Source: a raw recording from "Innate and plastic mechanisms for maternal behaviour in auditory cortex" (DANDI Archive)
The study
Mouse pups away from the nest emit ultrasonic distress calls, and virgin females can learn to retrieve them while co-housed with a mother and litter. The authors imaged calcium in excitatory or inhibitory neurons of the auditory cortex of female mice during tones, pup calls and calls morphed in tempo, to ask how much of the cortex's sensitivity to calls is innate and how experience and oxytocin shape it.

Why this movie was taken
It is one of many recordings, not chosen for what it shows, and may be uneventful. Mouse NV50 (C57BL/6), a co-housed virgin tested for retrieval every 12 hours, was imaged before co-housing, at first retrieval (this file) and 24 h later. Excitatory neurons carry a calcium indicator (type not recorded); a cell brightens as calcium rises with firing. Pup calls with altered inter-syllable intervals were played, but sound times are not stored. One grey panel, in vivo; 232 frames, 0 to 59.14 s, about 3.9 frames per second, an excerpt (raw frames 74-307 of 1220). A 3-frame running mean (0.8 s) and light smoothing blur fast changes. Contrast is fixed; no motion or bleaching correction; scale not recorded; the view may be rotated or mirrored.

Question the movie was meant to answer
Does the brightness of individual excitatory neurons change while tempo-morphed calls are played, and if so in which cells and when?

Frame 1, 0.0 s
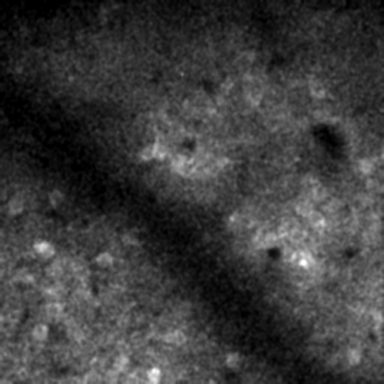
The auditory cortex of this virgin female is being watched through its excitatory neurons, which receive sound input from the thalamus and from each other, while local inhibitory cells (unlabelled here) restrain and time their firing. Spikes open voltage-gated calcium channels, and the indicator brightens as calcium enters, then dims over roughly a second or more as pumps clear it. The experiment asks which of these neurons respond to pup calls whose syllables come faster or slower than normal, at the session when this animal first retrieved a pup.

At this moment most of the labelled tissue sits at a low, diffuse glow, which is the summed signal of dendrites and axons packed between cell bodies. A handful of somata stand out: a few on one side of the broad dark band, and a compact bright spot next to a small dark hole on the other. Some fainter cells look like rings, as expected if the indicator is kept out of the nucleus. The band is probably a large surface vessel whose blood absorbs light above the imaging plane, and the holes are probably smaller vessels passing through it. One frame cannot separate firing cells from those with strong indicator expression or high resting calcium.

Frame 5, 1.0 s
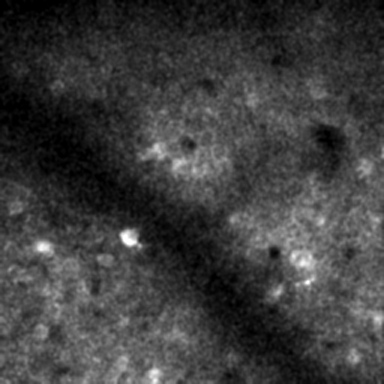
One excitatory neuron beside the large vessel has probably just fired a burst of spikes. Its soma was barely distinguishable from the surrounding neuropil at first, appeared faintly by 0.5 s and is now the brightest cell in view, with a small bright point at its edge that may be the base of a dendrite. The climb is spread over about half a second, partly because of the frame averaging, so the underlying calcium entry could have been faster. Most other somata, including the bright one farther from the vessel, changed far less, so this was not a field-wide volley.

Some of the change may be a slight shift in depth: the larger dark hole changed shape, a thin process near another hole faded, and the bright spot across the vessel became a ring with new bright patches beside it. The neuron could have partly entered the focal plane; a decay while its neighbours stay steady would favour firing. Without sound times, a call response cannot be told from spontaneous activity.

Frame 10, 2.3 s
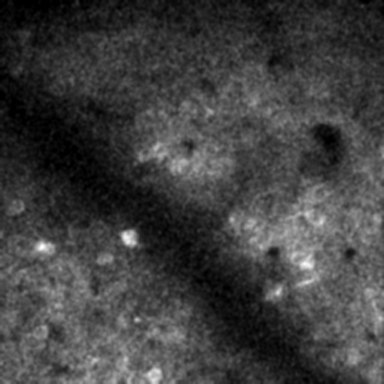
The neuron beside the large vessel is probably clearing the calcium from its burst. Its soma stayed near peak brightness until about 1.5 s, then dimmed steadily, and the small point at its edge faded too, though the cell is still well above its starting level. The brief plateau could reflect continued spiking or a saturated display. The nearby bright soma farther from the vessel held roughly steady, which favours firing in this one cell, with pumps and exchangers now removing calcium.

Across the vessel, a thin process beside a small dark hole appeared by 1.3 s, was clearest at 1.5 to 1.8 s and was nearly gone by 2.3 s, when another faint strand showed farther away. A dendritic calcium signal is possible, but the holes also changed shape and sharpness, so I think tilted processes are more likely passing through the focal plane as the tissue moves. That motion means the soma's decay is not conclusive.

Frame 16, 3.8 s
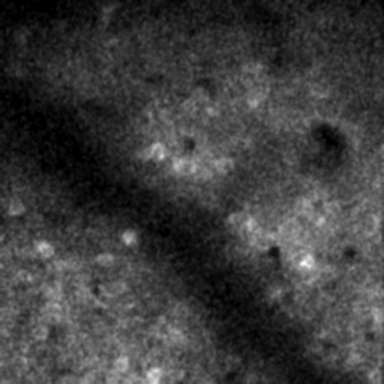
The neuron beside the large vessel is still losing signal, consistent with continued calcium clearance. Its soma dims mainly between 2.3 and about 3.3 s, then levels off, still well above the surrounding neuropil. The bright soma farther from the vessel now fades over the same period and looks rounder, so the earlier argument from a steady neighbour is weaker: both cells may have fired, or both may be shifting out of focus.

Tissue movement in depth could explain some of the rest. Across the vessel, thin processes are sharp until about 2.6 s and gone by about 3.3 s, as a bright patch at the vessel's edge dims. On the near side, a short thin process grows out from a tiny bright point, is clearest near 2.8 s and has also vanished by about 3.6 s. Over the same second a soma-sized patch farther along the vessel's far edge brightens, peaks near 3.1 s and begins to fade. It could be a cell with a modest calcium rise, or one drifting through the focal plane. Meanwhile the cell beside the small dark hole becomes compact again, as at the start. No new cell fires strongly.

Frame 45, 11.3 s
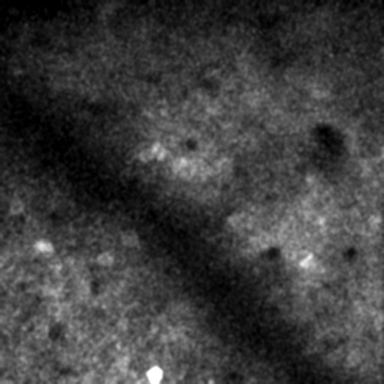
A second excitatory neuron, on the same side of the large vessel but well away from the first, has probably begun a strong, prolonged discharge. Its soma was only moderately bright at 4.1 s, nearly saturated the display by 4.6 to 5.1 s and is still saturated at 11.3 s. Clipping hides any peaks or early decay, so repeated bursts and one very large calcium load that clears slowly are both possible. Nearby vessel holes change little, so movement in depth is unlikely to explain so large and lasting a rise.

Two neurons across the vessel join in briefly. One deep in the tissue and one at the corner of the view rise together after 5.1 s, peak at 5.9 s and are nearly back to their starting levels by about 7.2 s. They lie far apart, so shared input to a few cells is possible, though one coincidence proves little.

The first vessel-side neuron meanwhile fades progressively, becoming faint by about 8.7 s and now almost merging with the neuropil. A decay this long suggests a large calcium load or some continued firing. Its neighbour farther from the vessel does not hold steady: it sinks to a dim, irregular ring by about 7.2 s and brightens again by 8.2 s, so it is a poor reference for judging focus. Across the vessel, the cell beside the small hole only fluctuates. Activity thus looks sparse, and its link to calls remains unknown.

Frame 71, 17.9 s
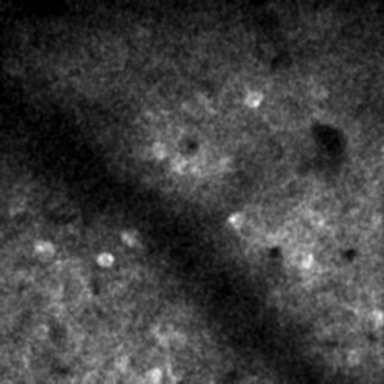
Several excitatory neurons have probably just fired almost together. Between 16.9 and 17.9 s, a compact soma on the near side of the large vessel, one at the vessel's far edge and one deeper in the tissue across it all brighten sharply. The far-edge cell starts by 17.4 s, the compact cell by 17.7 s and the deep cell by 17.9 s, a stagger too small to order securely after the frame averaging. The first vessel-side neuron had begun a modest rise by about 16 s. Because the vessel holes keep much the same shape, and these cells are scattered while most neighbours and the neuropil barely change, shared input to a subset of cells fits better than focus drift. That input could be a call or a spontaneous cortical volley.

Two other cells were active earlier in this interval. A neuron at the margin of the view, across the vessel, peaks at 12.0 s with a thin process pointing at it, probably its dendrite, and takes about a second to lose half its rise. Then a different soma at the vessel's far edge, near the small-hole cell, brightens with a short process lined up with it, peaks by about 13.1 s and fades until about 15 s. This pair had brightened around 1.5 s alongside the first vessel-side neuron, but now that neuron stays dark, so the pair probably belongs to one cell that can fire independently.

The strongly active second neuron has meanwhile probably stopped its intense firing. Its soma is still clipped at 12.3 s, shrinks to a small bright core by 14.6 s and is only moderately bright by 15.6 s, consistent with calcium being cleared once spiking eases.

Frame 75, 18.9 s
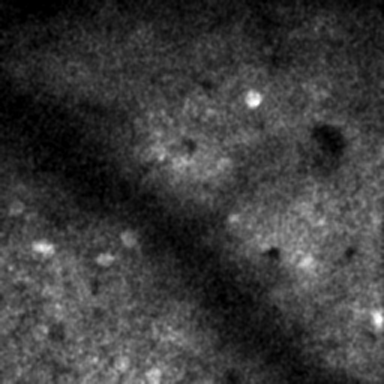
The excitatory population is probably still active, but in changing members. The margin neuron across the large vessel fires again, rising sharply from 17.9 s to near saturation by 18.4 s, along with the thin process pointing at it. The process has almost faded by 18.9 s while the soma stays bright, the same order as near 12 s. A thin dendrite is expected to clear calcium faster than a soma, having more membrane for its volume, but it could also have left the focal plane. The deeper neuron that began rising earlier climbs with it, peaks at 18.4 s and has only begun to dim by 18.9 s, consistent with a strong burst followed by slow clearance. These two cells lie far apart and peak together, which favours shared input.

The two other neurons of that group behave differently: the one at the vessel's far edge loses half its rise within about 0.3 s of its peak, and the compact one on the near side does the same from 18.2 s and flattens. That is fast for calcium clearance, and the small vessel holes change shape too, so my case for a shared volley over focus drift is weaker for these two.

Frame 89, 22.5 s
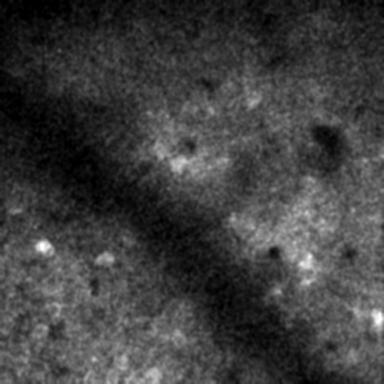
Two of the recently active excitatory neurons are probably clearing calcium, and one has then probably fired again. The deeper neuron across the large vessel dims steadily from 18.9 s. It has lost half its rise about 1.3 s after its 18.4 s peak and is close to its starting level by about 20.7 s. A smooth decay of this kind, while the bright soma on the near side holds, fits pumps removing calcium after spiking stops, and supports real firing in this cell. The first vessel-side neuron also fades back into the neuropil.

The margin neuron fades over a similar time, shows only a small bump around 21.3 s and is faint again at 22.0 s. It then climbs steeply and is bright by 22.5 s, when the thin process pointing at it reappears. A new burst is likely, its third in this excerpt. At 22.5 s the cell beside the small hole also splits into patches and the short process beside it begins to glow, as at 1.0 s, so movement in depth could contribute. Neither rise can be tied to a call.

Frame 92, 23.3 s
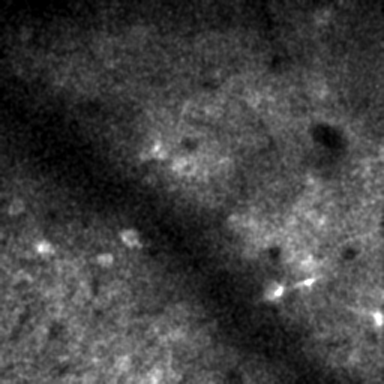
The far-edge neuron next to the small-hole cell, across the large vessel, has probably fired again. Its soma brightens by 22.8 s and keeps rising to 23.3 s, together with the short thin process lined up with it, which is probably its dendrite. The first vessel-side neuron follows, faint at 23.0 s and a clear ring with its small edge point by 23.3 s.

A similar combination appeared around 1.0 to 2.6 s, which could mean one ensemble firing again or the tissue returning to an earlier depth. But the far-edge soma and its process also flared near 13 s while the vessel-side neuron stayed dark, so these cells do not always come and go together. That is easier to explain by separate cells whose firing sometimes overlaps than by a single returning plane.

Some movement in depth probably still contributes: the large hole changes shape, a small hole on the near side becomes hard to see and the neuropil texture changes. The margin neuron stays bright, consistent with its latest burst, while the bright near-side soma dims only slightly.

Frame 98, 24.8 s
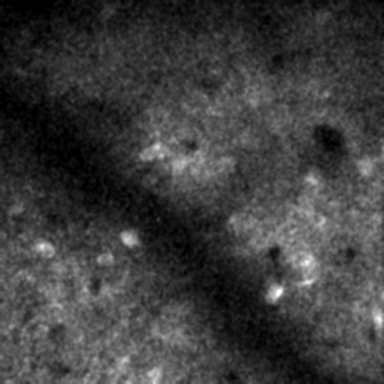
The margin neuron across the large vessel is probably clearing calcium after its latest burst. Its soma falls from near saturation to moderately bright by 24.8 s, and the thin process pointing at it is lost by about 24.1 s. The far-edge soma next to the small-hole cell stays bright throughout, while the short process lined up with it dims steadily. That fits a dendrite clearing calcium faster than its soma, if the two belong to one cell.

Changes in cell outline suggest movement in depth is contributing. The first vessel-side neuron goes from ring to filled disc by 24.6 s, as if the optical section had moved off its indicator-free nucleus, whereas the bright soma farther from the vessel goes from compact to ring-like and dims. Two faint patches near the large hole also emerge from about 24.1 s, as that hole's outline changes. The far-edge soma's persistence through this favours real raised calcium there, but I see no clear new volley.

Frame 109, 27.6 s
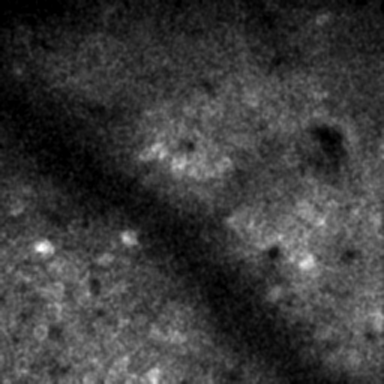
The neuron at the vessel's far edge is probably clearing calcium after its firing stopped. Its soma dims steadily from 24.8 s and is only a faint disc by 26.6 s, then levels off. The short process lined up with it is almost lost by 25.3 s, again ahead of the soma, as expected if it is that cell's thin dendrite. The margin neuron also keeps fading, more gradually, into the neuropil.

The first vessel-side neuron dims only slightly over the same interval, so the fall is not shared by all cells. That could mean slower clearance or continued firing there, or just a different position in depth.

Movement in depth still contributes. The small-hole cell goes from patches to a compact spot by 27.1 s, while the bright near-side soma farther from the vessel goes from ring to filled and brightens. A return toward the starting depth explains both more simply than new firing, and could exaggerate the far-edge cell's decline. No clear new burst appears.

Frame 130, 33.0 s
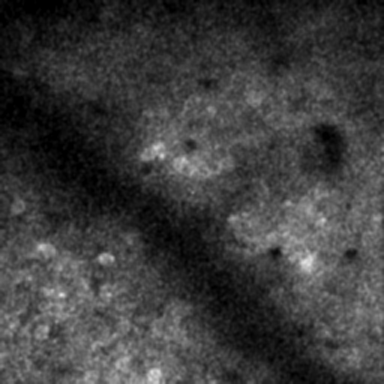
An excitatory neuron deep on the near side of the large vessel has probably fired a brief burst, the clearest single-cell event so far. Its soma was already in focus as a faint ring at 27.6 s and held that level to 30.0 s. It flared by 30.2 s, peaked near saturation at 30.7 s, lost half its rise within about 0.5 s, then decayed more slowly almost to its starting level by 33.0 s. The ring outline persists while neighbours and the adjacent dark hole change little, so calcium rising in cytoplasm around an indicator-poor nucleus fits better than focus drift. The fast rise and slower fall fit spike-driven entry followed by clearance. Small bright points beside it at 30.2 s may be its processes.

The first vessel-side neuron fades nearly into the neuropil, while a soma close by brightens gradually, most by 33.0 s. Such opposite slow trends could be activity or drift in depth; the bright soma farther from the vessel turning dimmer and ring-like favours some drift. Only one cell clearly bursts, so activity here looks sparse.

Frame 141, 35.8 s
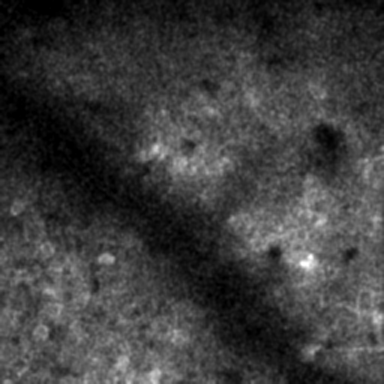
Thin neurites are now the most active-looking elements, probably stretches of dendrite or axon taking up calcium. On the near side of the large vessel, one short process appears by 34.1 s, peaks at 34.3 to 34.6 s, fades by 34.8 s and is gone at 35.3 s. It is the same stretch that appeared briefly near 2.8 s, so it recurs. It stays in place and keeps its shape, which would suit brief calcium entry from back-propagating spikes or local input. But the soma-sized patch far across the vessel that brightened with it then also brightens weakly now, peaking at 34.6 s, so a return to the same depth is an equally good explanation. No soma is visibly attached.

A compact soma near the vessel, probably the one that brightened toward 33.0 s, brightens and fills from 34.1 to 34.8 s, holds, then dims by 35.8 s, fitting a modest burst and clearance.

Across the vessel, a strand near the small-hole cell shows only at 35.3 s. Branching processes near the margin of the view appear from 35.1 s and peak at about 35.6 s, and the margin neuron itself begins to rise by then, while the small-hole cell approaches saturation. One active branching neuron, most likely the margin cell, or a depth shift could explain these.

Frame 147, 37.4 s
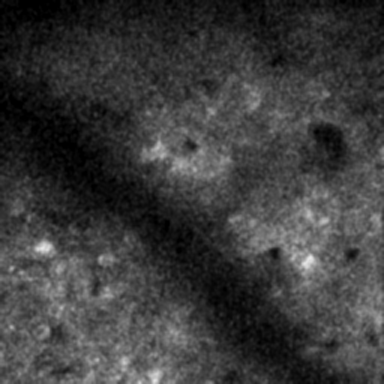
The margin neuron across the large vessel has probably fired again, with its branches leading. The branching processes were brightest by about 35.6 s; the soma keeps climbing to 36.4 s, has lost half its rise by about 37.1 s and is near its starting level by 37.9 s. The branches have faded largely by about 36.9 s, ahead of the soma. That order repeats this cell's earlier episodes, so the branches may well be its dendrites, although I cannot see a continuous join.

Tissue movement probably contributes as well. On the near side, the soma that I take to be the long-bright one was a dim ring at 35.8 s. It fills in mainly from 36.1 to 36.6 s and keeps brightening to 37.4 s, and the large hole's outline changes, as if a different optical section were now in view. A burst in that soma remains possible, since its rise continues after the branches have gone, and small bright points nearby could be its neurites.

The compact soma nearer the vessel dims gradually and looks more ring-like by 37.4 s, consistent with calcium clearance plus drift. The small-hole cell also falls from near saturation but stays bright.

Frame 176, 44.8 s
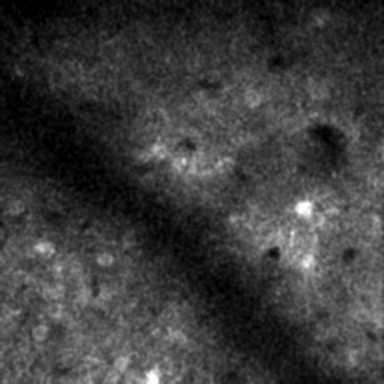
An excitatory neuron across the large vessel, between the large hole and the small-hole cell, has probably just fired a strong burst. It is barely distinguishable from the neuropil at 44.0 s and near saturation by 44.8 s, with thin strands, possibly its dendrites, appearing between it and the small-hole cell.

Just before it, the second neuron, the near-side cell that had stayed saturated for so long after 5 s, has probably fired again. Its soma starts to rise by 43.5 s and peaks at 44.0 s. A short process joined to it and a branching strand beyond are clear at 43.8 to 44.0 s and gone by about 44.8 s, while the soma is still bright, as expected if thin dendrites clear calcium first. This rise leads the other cell's by over half a second, so one shared input is not required.

The long-bright near-side soma turns ring-like over the same step, so some drift in depth is likely, but most vessel holes stay recognisable and a rise this large in one compact soma is hard to explain by drift alone. A slow decay would support firing.

Earlier, the far-side margin neuron brightens by 39.9 s with its thin process. The process is faint by 41.0 s and gone by 42.2 s, while the soma fades more slowly and is nearly lost by 43.5 s. This repeats the earlier order and fits faster dendritic clearance, making recurrent firing there more likely.

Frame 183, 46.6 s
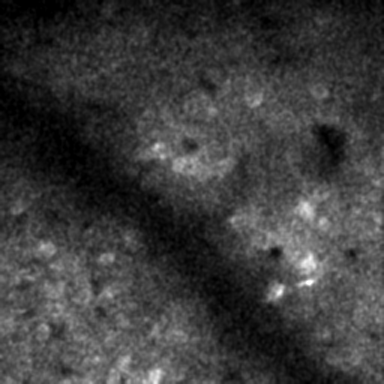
The neuron at the large vessel's far edge has probably fired again, with the short process beside the small-hole cell. Both are absent at 45.6 s. By 46.1 s the process is already distinct while the soma is faint, and both are bright by 46.6 s. The process also faded before the soma in the earlier episode, so leading the rise too fits a thin dendrite of the same cell, where calcium changes faster than in a bulky soma.

Depth movement remains an alternative. The small-hole cell broadens into patches, the large hole's outline changes and faint ring-shaped somata appear near it. But the first vessel-side neuron stays dark, as it did when this pair flared near 13 s, so a single optical section returning with all its contents does not account for the episode. Firing of this one cell does so more simply.

The neuron that flared by 44.8 s peaks until 45.1 s and then declines smoothly, losing half its rise by about 46.4 s. Such a steady fall over more than a second, beginning before the far-edge pair appears, fits calcium clearance and supports a real burst. The second neuron on the near side also dims, gradually.

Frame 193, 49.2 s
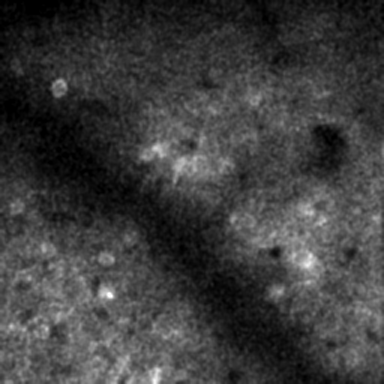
The far-edge neuron across the large vessel is probably clearing calcium after its last burst. Its short process has already lost most of its signal by 47.1 to 47.4 s, ahead of the soma, again as expected of a thin dendrite. By 47.9 s the process is almost lost and the soma keeps about two fifths of its rise; both then partly return together by 48.6 s. Weak renewed firing would do this, though a near-side ring-shaped soma also sharpens briefly at 47.9 s, so a focus shift is possible.

The neuron that flared by 44.8 s keeps fading until 47.9 s and then levels off without recovering when the far-edge pair does, which strengthens the case for real calcium clearance there.

Two other excitatory neurons probably begin firing. A ring-shaped soma farther along the vessel's far edge emerges at 47.9 s and is brightest at 49.2 s, while a compact near-side soma beside a small vessel rises from 48.4 s and jumps by 49.2 s. Shared input could explain the coincidence, but the fluctuating ring could also be moving into focus.

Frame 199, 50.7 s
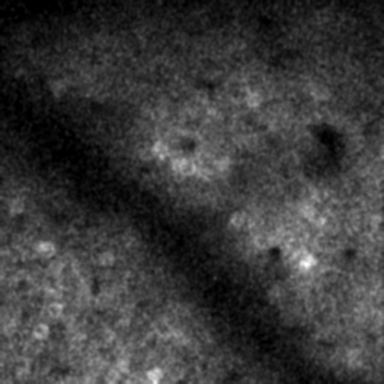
An excitatory neuron on the near side of the large vessel has probably fired a second burst. The deep, ring-shaped neuron that flared at 30.2 s brightens from 49.4 s, is near its peak from 49.7 to 50.2 s, then falls back to a moderate ring by 50.7 s, losing half its rise in about 0.5 s as it did before. Its outline stays constant throughout, so calcium entry into its cytoplasm fits better than a focus shift, and the repeat makes it a recurrent responder.

The long-bright soma closer to the vessel rises with it and dims more slowly. That could be shared input, but this cell has swung between dim ring and filled disc many times, usually without the deep neuron, and does so again here. I would not read the coincidence as a joint burst.

The compact soma beside the small vessel fades by about 50.4 s, and the far-edge ring follows, mostly between 49.7 and 50.2 s. Each loses half its rise in roughly 0.8 s, no faster than the deep neuron, so clearance after a burst is possible for both. Another small ring and a thin strand emerge nearby around 50.2 s, so drift in depth may still contribute. No link to calls can be tested.

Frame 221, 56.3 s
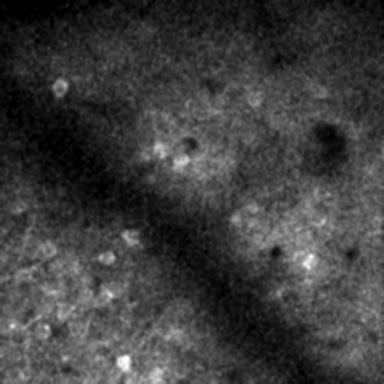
Near-side excitatory neurons are probably firing in overlapping but different patterns, which suggests partly shared input. The deep ring-shaped neuron dims by 52.5 s, flares by 53.5 s, peaks at about 53.9 s, is still bright at 54.5 s and fades by 55.3 s. With its outline again constant, this strengthens its case as a recurrent responder. The small compact soma closer to the vessel flares with it, though it took no part near 50 s, dims, then brightens again at 55.3 s without it. That mismatch is hard to explain by one depth shift and fits a second burst. The long-bright soma peaks around 51.7 s, stays fairly bright until 53.5 s, then decays to a dim ring, as it has often done.

Another near-side soma saturates by 55.3 s with a thin process joined to it, probably a dendrite; the soma is still very bright at 56.3 s, consistent with a large calcium load.

By 56.3 s, neurites, the first vessel-side neuron and a far-edge ring appear together while the small-hole cell becomes patchy. The tissue has begun to slide sideways since 55.8 s, so movement, which may include depth, probably contributes. Yet the far-edge neuron beside the small-hole cell barely brightens now, so this is not the earlier combination returning intact, and some of these cells could be active.

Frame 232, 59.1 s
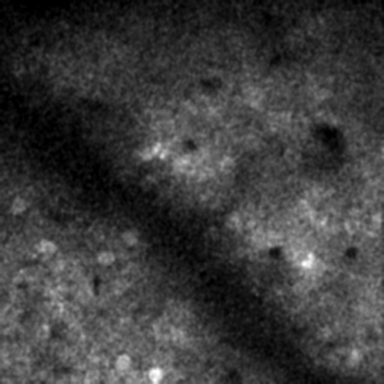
The second neuron, the near-side cell at the edge of the view that was saturated for seconds after 5 s and fired again at 44 s, has probably fired a third strong burst and begun to clear its calcium. Its soma is moderately bright at 56.3 to 57.3 s, jumps to near saturation by 57.6 s, peaks at about 58 s and shrinks to a smaller bright core by 59.1 s. Thin strands nearby at 57.9 to 58.1 s may be neurites, though none visibly joins it, and a partly visible bright spot along the same edge rises and falls with it.

The adjacent soma that saturated earlier decays smoothly from about 55.6 s, losing half its rise in 1.5 s, and is still falling as its neighbour climbs. Opposite courses in two neighbouring cells are hard to explain by one depth shift, and fit separate bursts.

The long processes disappear by 56.8 s and the far-edge ring collapses between 56.8 and 57.3 s, while the first vessel-side neuron fades to a faint disc. The tissue moves most here, sliding sideways by about a tenth of a soma's width at 57.1 s and then back, so drift probably contributes, especially to the ring's fast loss.

Over the excerpt, individual cells do change, sparsely and sometimes repeatedly, but without sound times none can be called call-responsive.

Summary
Excitatory neurons of auditory cortex receive thalamic and local input, and in awake rats only a few percent fire strongly at any instant (PMC2214813). Spikes admit calcium, which the indicator reports, and pumps and exchangers then clear it. Here most somata and the neuropil stayed low while a few cells brightened at different times. One near-side neuron at the edge of the view saturated the display from about 5 to 12.3 s, then fired again at 44 s and 58 s. Several scattered somata rose together around 18 s; the deep one and the margin one across the vessel decayed slowly enough to favour firing clearly. A deep near-side ring-shaped neuron flared at 30.7, about 50 and 53.9 s with a constant outline. The margin neuron brightened five times (12, 18, 23, 36 and 40 s), usually with thin processes. A far-side soma flared at 45 s. A far-edge soma and its short process brightened together near 1.5, 13, 23 and 46 s, with the first vessel-side neuron on only some of those occasions. Some movement in depth is likely, and a small sideways shift occurred after 55.8 s, but one returning optical section does not explain these changes.

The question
The movie answers this partly. Individual excitatory neurons do change brightness, sparsely and in changing combinations. The clearest are the near-side edge neuron (5 to 12.3 s, 44 and 58 s), the deep neuron across the vessel (peak 18.4 s, gone by about 21 s), the recurrent ring-shaped neuron (30.7, about 50 and 53.9 s), the far-side soma at 45 s and a near-side soma beside the edge neuron at 55.5 s. The margin neuron and the far-edge soma with its process are probable. The first vessel-side neuron is less certain, and the long-bright near-side soma is doubtful because it kept changing between ring and filled disc. Without sound times, no cell can be called call-responsive or tempo-tuned, and learning effects cannot be judged.

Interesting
1. The same few neurons fired repeatedly while most stayed quiet, and partnerships changed. The deep ring-shaped neuron fired near 50 s without its compact neighbour, with it at 53.8 s, and the neighbour rose alone at 55.3 s. They may share some input while receiving private drive as well. Fairly sure of the mismatch, unsure of the cause. Motion-corrected traces aligned to repeated calls, with pairwise correlations in silence, would test it.

2. Thin processes beside the far-edge and margin neurons faded before the somata, and at 46.1 s one rose first. Small dendrites may handle calcium faster than somata; surface-to-volume ratio is known to set such speeds in cortical spines and dendrites (PMC2034355). In another recording of this mouse at the same stage, the far-edge soma and its process again rose and fell together (correlation 0.77), but not with the first vessel-side neuron (-0.28), which supports one cell. Moderate confidence. Fast volumetric imaging with a static structural marker, plus tracing of single cells, would test it.

3. Changing hole outlines and neurites that appear in groups suggest the brain shifts in depth. In awake mice, breathing, locomotion or licking can move it, which disturbs small structures more than somata (PMC7318612), and locomotion on average lowers auditory cortical activity (PMC10499203), so movement and state could be confounded with sound. Fairly sure of some shift, guessing the cause. Video of the animal and a calcium-insensitive red marker would separate them.

